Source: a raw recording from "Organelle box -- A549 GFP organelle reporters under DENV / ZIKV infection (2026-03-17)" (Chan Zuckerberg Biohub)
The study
Live A549 human lung adenocarcinoma cells, each well carrying one GFP-tagged marker (NPM1, H2BC21, ACTB, SLC3A2 or G3BP1), were imaged in 3D every 6 hours on a spinning-disk confocal in two uninfected wells, a dengue-infected well and a Zika-infected well. The collection pairs organelle reporters with label-free phase across infection conditions.

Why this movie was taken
It is one of 9 dengue fields with the ACTB marker, all from well C3; Zika (D3) and uninfected (A3, B3) fields serve for comparison. It was not chosen for what it shows and may be uneventful. Left panel: GFP-tagged ACTB (actin cytoskeleton), a maximum projection that may not span the cells' whole depth, shown with gamma 0.7 and fixed contrast; the brightest parts can saturate. Right panel: one plane of phase reconstructed from brightfield, same field. 0.353 µm per pixel. Five frames, at 0, 6, 12, 18 and 24 h after the first; filming began a few hours after virus was added, dose not given. No channel reports which cells are infected. Cells can move, divide or detach unseen between frames. Bleaching, drift and focus are uncorrected. Fields of one well may overlap and are not independent replicates.

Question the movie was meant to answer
Do actin distribution, cell shape and cell number change over 24 h in a dengue-exposed well, and does any change differ from that in uninfected or Zika wells?

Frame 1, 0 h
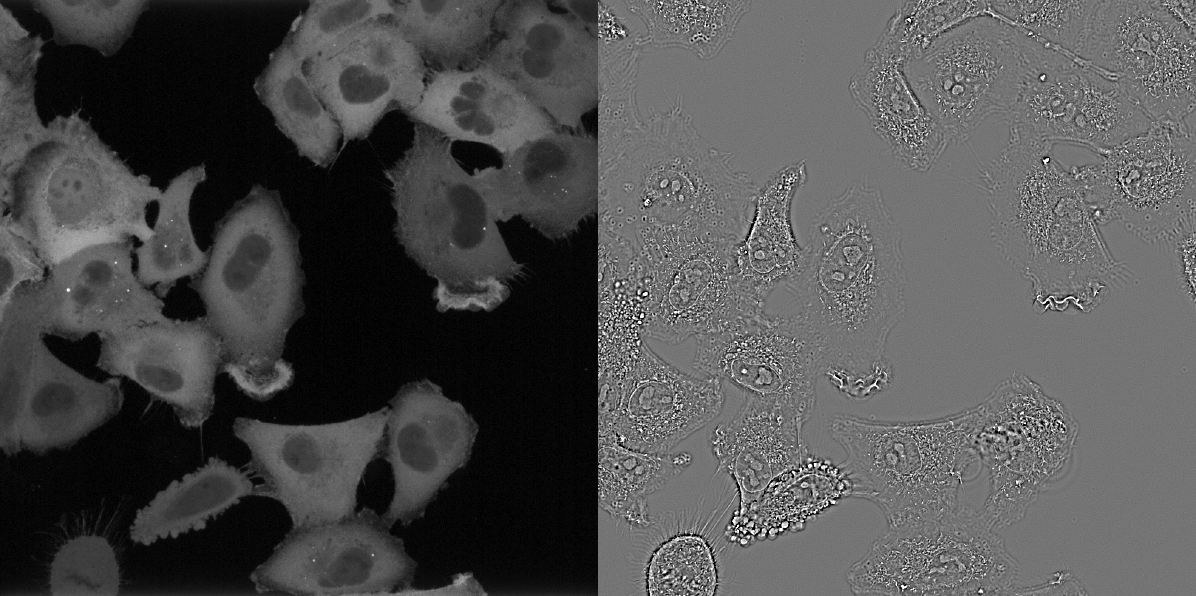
These A549 lung epithelial cells use actin to hold their shape, crawl and divide. Subunits shuttle between a soluble pool and filaments: branched networks push the membrane out, parallel bundles make filopodia, and myosin-bearing filaments contract. GFP-ACTB reports both pools, so the even cytoplasmic haze, dark over the nuclei, is probably largely soluble actin, and few stress fibres stand out. Dengue replicates on ER membranes, and in ECV304 cells it has been reported to rearrange actin within the first hour and again from one day, with stress fibres largely lost by day three [PMC2930870]. The experiment asks whether that shows here over 24 h, but nothing marks which cells are infected.

A few hours after virus was added, most cells look well spread and attached, in loose islands with open space to move into. Some dark gaps are not empty: phase shows two flat, nucleated cells with almost no ACTB signal at lower left, probably cells that do not express the tag. Two cells push ruffles into open space: actin is concentrated in a crescent at one edge, and phase shows the membrane there thrown into folds. Concave margins between anchored corners suggest actomyosin tension. One cell has rounded up, still tethered by radiating retraction fibres, and a dark bar across its middle is probably a metaphase plate, so division likely continues. Its neighbour is covered in blebs, which could mean respreading after mitosis, stress or early death. One cell has a multilobed nucleus and others are indented; uninfected fields show kidney-shaped and lobed nuclei at this time too, so this shape is no sign of virus.

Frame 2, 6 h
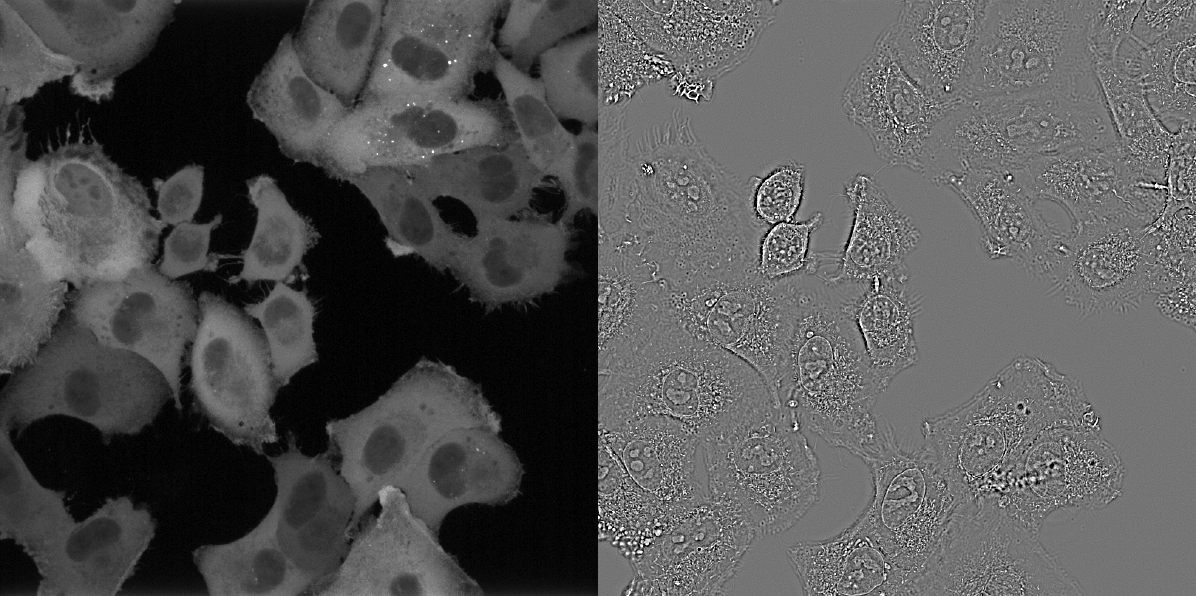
The cells keep crawling, spreading and probably dividing, with no sign yet of widespread actin collapse or cell loss. Two small, thick cells now sit side by side where one narrow cell had been, and a second compact pair linked by thin actin-containing strands lies nearby. Both are probably recent daughters still respreading, although six hours between frames hides the divisions and leaves parentage uncertain. The metaphase-like and blebbing cells are no longer recognisable; respreading would explain this, but so would departure or detachment.

Both large ruffle crescents are gone, as expected for branched actin that turns over within minutes, while smaller actin-rich edges appear elsewhere, one of them folded in phase like a new ruffle. The wide cell at left now carries broad bright ACTB bands along two flanks. Phase shows no folds there, so these are probably thicker or overlapping margins, not ruffles. In the lower island, two cells have closed the gap between them and share a broad front facing open space, so adhesion and protrusion still work. Two upper cells contain many bright ACTB puncta, perhaps actin on vesicles or aggregates; a few cells had sparse puncta earlier and uninfected cells carry them too, so they cannot be assigned to dengue.

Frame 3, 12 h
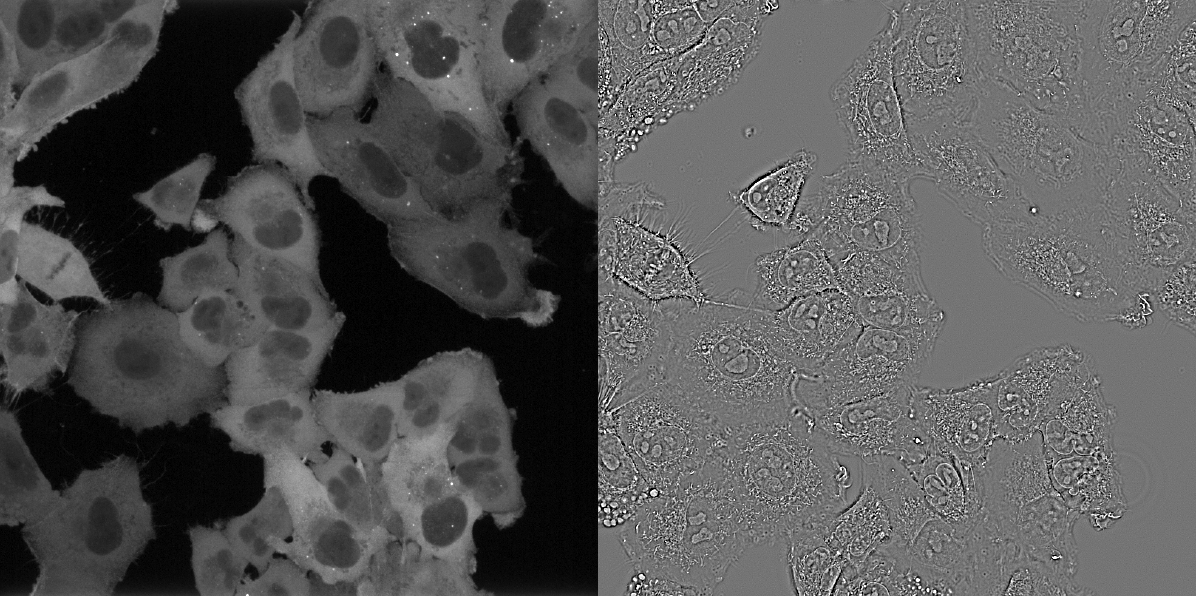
The cells are still dividing, and by joining neighbours they have begun to merge the islands. Small cells, several with closely paired nuclei, now fill the lower island and join it to the central group, so proliferation probably contributed, though migration could too. At the left edge, a cell carries a dark bar across evenly bright ACTB, probably a metaphase plate, with retraction fibres still gripping the substrate. Actin-rich ruffles cap the tip of one elongated cell and edge a compact triangular cell, so protrusion persists. Small blebs line the open edge of an elongated upper-left cell.

Kidney-shaped or lobed nuclei, already present in some cells at the start, are now prominent in the central and lower cells. Daughters after mitosis can have nuclei that curve around the centrosome and Golgi, which fits the facing pairs. Flaviviruses can also make nuclei bean-shaped: in astrocytoma cells this accompanies a compact ER compartment that matures within 24 h of Zika infection but nearer 48 h with dengue [PMC8699624]. Uninfected A549 fields show the same nuclear shapes at this time, so virus is not needed to explain them, though an effect in some cells cannot be excluded. ACTB puncta persist in a few cells without spreading generally, and the actin haze shows no collapse.

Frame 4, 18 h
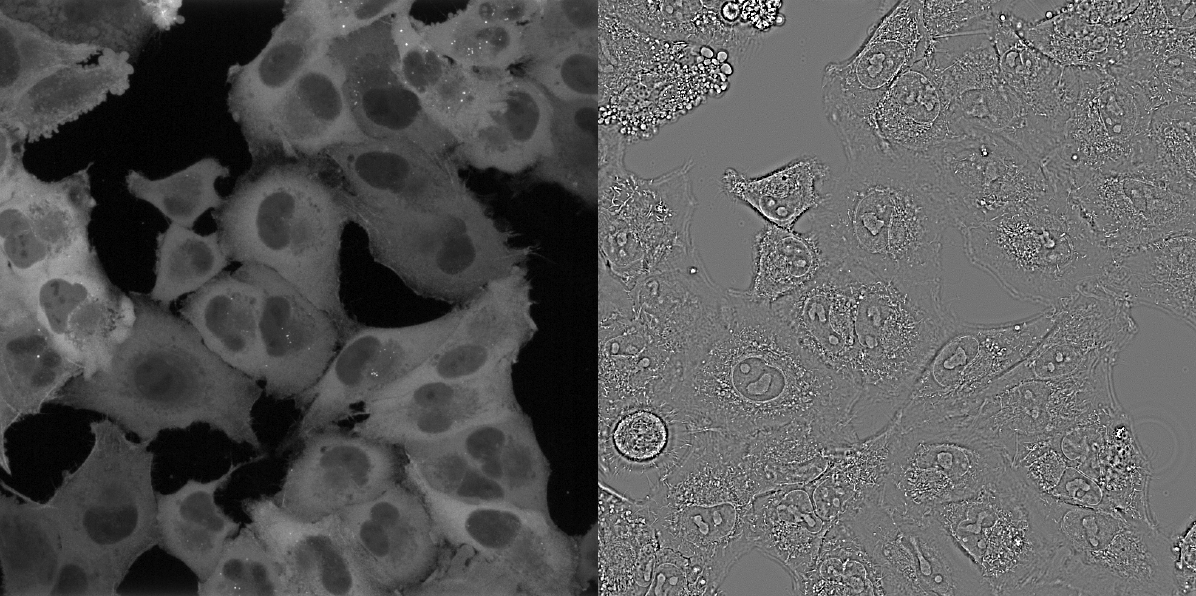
The cells keep joining into a sheet, so adhesion and protrusion still work. The lower island's front has reached the upper group, enclosing an open space of about 720 µm² whose smooth, concave edges suggest actomyosin tension. The upper cell's ruffled tip has given way to fine spikes. Where the metaphase-like cell stood, two bright cells with indented nuclei now lie spread, probably its daughters, though the division fell between frames.

Many nuclei now curve around a rounded, ACTB-poor zone, sometimes dotted with puncta. The zone probably holds crowded organelles that exclude soluble actin, such as Golgi and centrosome or viral replication membranes. Its presence in broad, well-spread cells makes recent mitosis a less complete explanation. Uninfected A549 cells form similar curved nuclei and zones, so ordinary organelle crowding is enough to make them.

Blebs crowd the margins of the upper-left cells, larger than the small ones along this edge at 12 h, suggesting local detachment of membrane from cortex, as in stress, early death or bleb-based movement. At lower left, a cell has rounded up where a flat, nucleated cell without ACTB signal lay at 12 h. It is about 20 µm across, smooth and still tethered by retraction fibres, so it is probably a non-expressing cell entering mitosis, although its chromosomes cannot be seen. General actin collapse is still absent.

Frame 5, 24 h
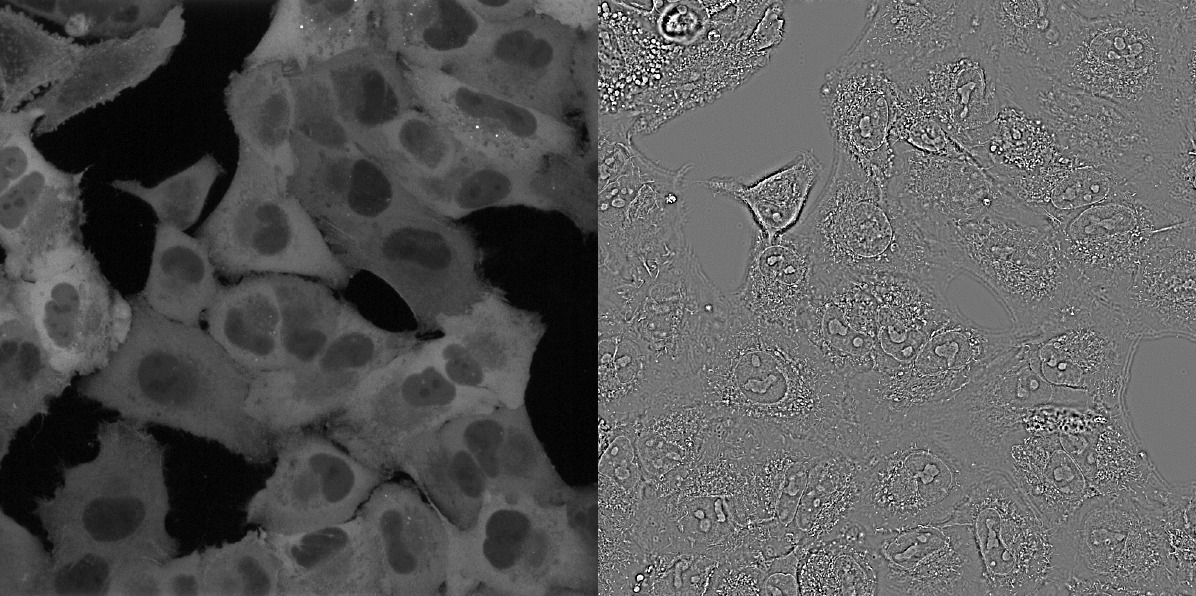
The cells continue knitting into a sheet. The enclosed space has halved to a narrow lens of about 340 µm² as its bordering cells spread or shift inward, and the gap beside the central pair has closed. A thin actin line follows part of the lens's smooth rim, consistent with tension, but protrusion could also be closing it.

At upper left, the leading cell has lost its large blebs and now ends in a broad tip with a finely scalloped side. If it is the same cell, its cortex has reattached to the membrane, making early death less likely there. The recovery is not general: the cell behind it is still packed with small round blebs in phase, and a rounded body sits above them. At lower left, two flat cells with closely apposed nuclei and no ACTB signal now lie where the rounded cell had been, so it probably divided and its daughters respread.

Indented nuclei beside ACTB-poor zones persist, as they do in uninfected cells, which points to lasting organelle crowding without needing viral membranes. Puncta remain confined to a few cells, and the overall slight dimming could be bleaching or thinner spreading.

Over 24 h this field shows growing cell cover without general actin collapse. Uninfected fields fill in much the same way, so no dengue effect stands out here, though infection status is unknown.

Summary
A549 cells recycle actin between a soluble pool and filaments that push, grip and contract. At 0 h, loosely grouped cells held anchored, concave margins, and two pushed out ruffles; a rounded cell carried a probable metaphase plate. By 6 h those ruffles had gone and compact, probably newly divided pairs had appeared. At 12 h another probable metaphase plate was present and small cells had joined the lower and central groups. By 18 h two cells, probably its daughters, lay spread in its place, and the sheet enclosed an open space that halved to a narrow lens by 24 h. Cells without ACTB signal occupied lower-left "gaps" throughout; one rounded up at 18 h, and two flat cells lay there at 24 h, probably its daughters. Indented nuclei beside ACTB-poor zones were present from 0 h and prominent from 12 h. Upper-left blebs, small at 12 h and large at 18 h, had gone from one cell by 24 h but persisted on its neighbour.

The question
Partly. Within this field, actin stays mostly diffuse, with edge ruffles and spikes that come and go and no general collapse. Occupied area in phase, including ACTB-dark cells, rises from roughly 68% to 93%, with probable mitoses and migration both contributing; an exact cell count is not possible from ACTB. Against controls, no clear dengue effect appears: three uninfected fields from two wells filled in similarly (about 53–66% to 86–100%) and showed similar ruffles, puncta, mitotic rounding and curved nuclei, and a second dengue field also stayed intact. One Zika field looked different by 24 h, with shrunken, rounded and blebbing cells opening gaps in a sheet that had been nearly closed; it began denser, so density may contribute. Rough nuclear outlines overlapped between dengue and uninfected fields but missed many nuclei, so a moderate dengue effect on nuclear shape is not ruled out. One dengue and one Zika well, unknown infection status and a 24 h window limit all of this.

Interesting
1. Cells without visible ACTB signal. Phase shows flat, nucleated cells in ACTB-dark areas from 0 h here and in an uninfected field, so dengue is not needed to explain them. They could have lost or silenced the tag; one probably divided between 18 and 24 h. I am confident they are there, unsure why. Test: inspect the full stack, stain with phalloidin and genotype sorted dark cells.

2. Nuclei curved around ACTB-poor zones. Uninfected cells have them too, so Golgi, centrosome or recent mitosis probably suffice in many cells. In astrocytoma cells, bean-shaped nuclei accompany a viral ER compartment that matures by 24 h with Zika and nearer 48 h with dengue [PMC8699624]. I am confident of the shape, not of the cause in any one cell. Test: score nuclei blind across all wells, then stain the same cells for dsRNA or NS3, Golgi and centrosome.

3. Zika, not dengue, disturbs the sheet by 24 h in the fields compared. A faster Zika cycle would explain it, as would dose or density. Confidence is low to moderate, from one Zika field. Test: compare all Zika and dengue fields, matched for density and infection marker, over at least 48 h with a caspase reporter.

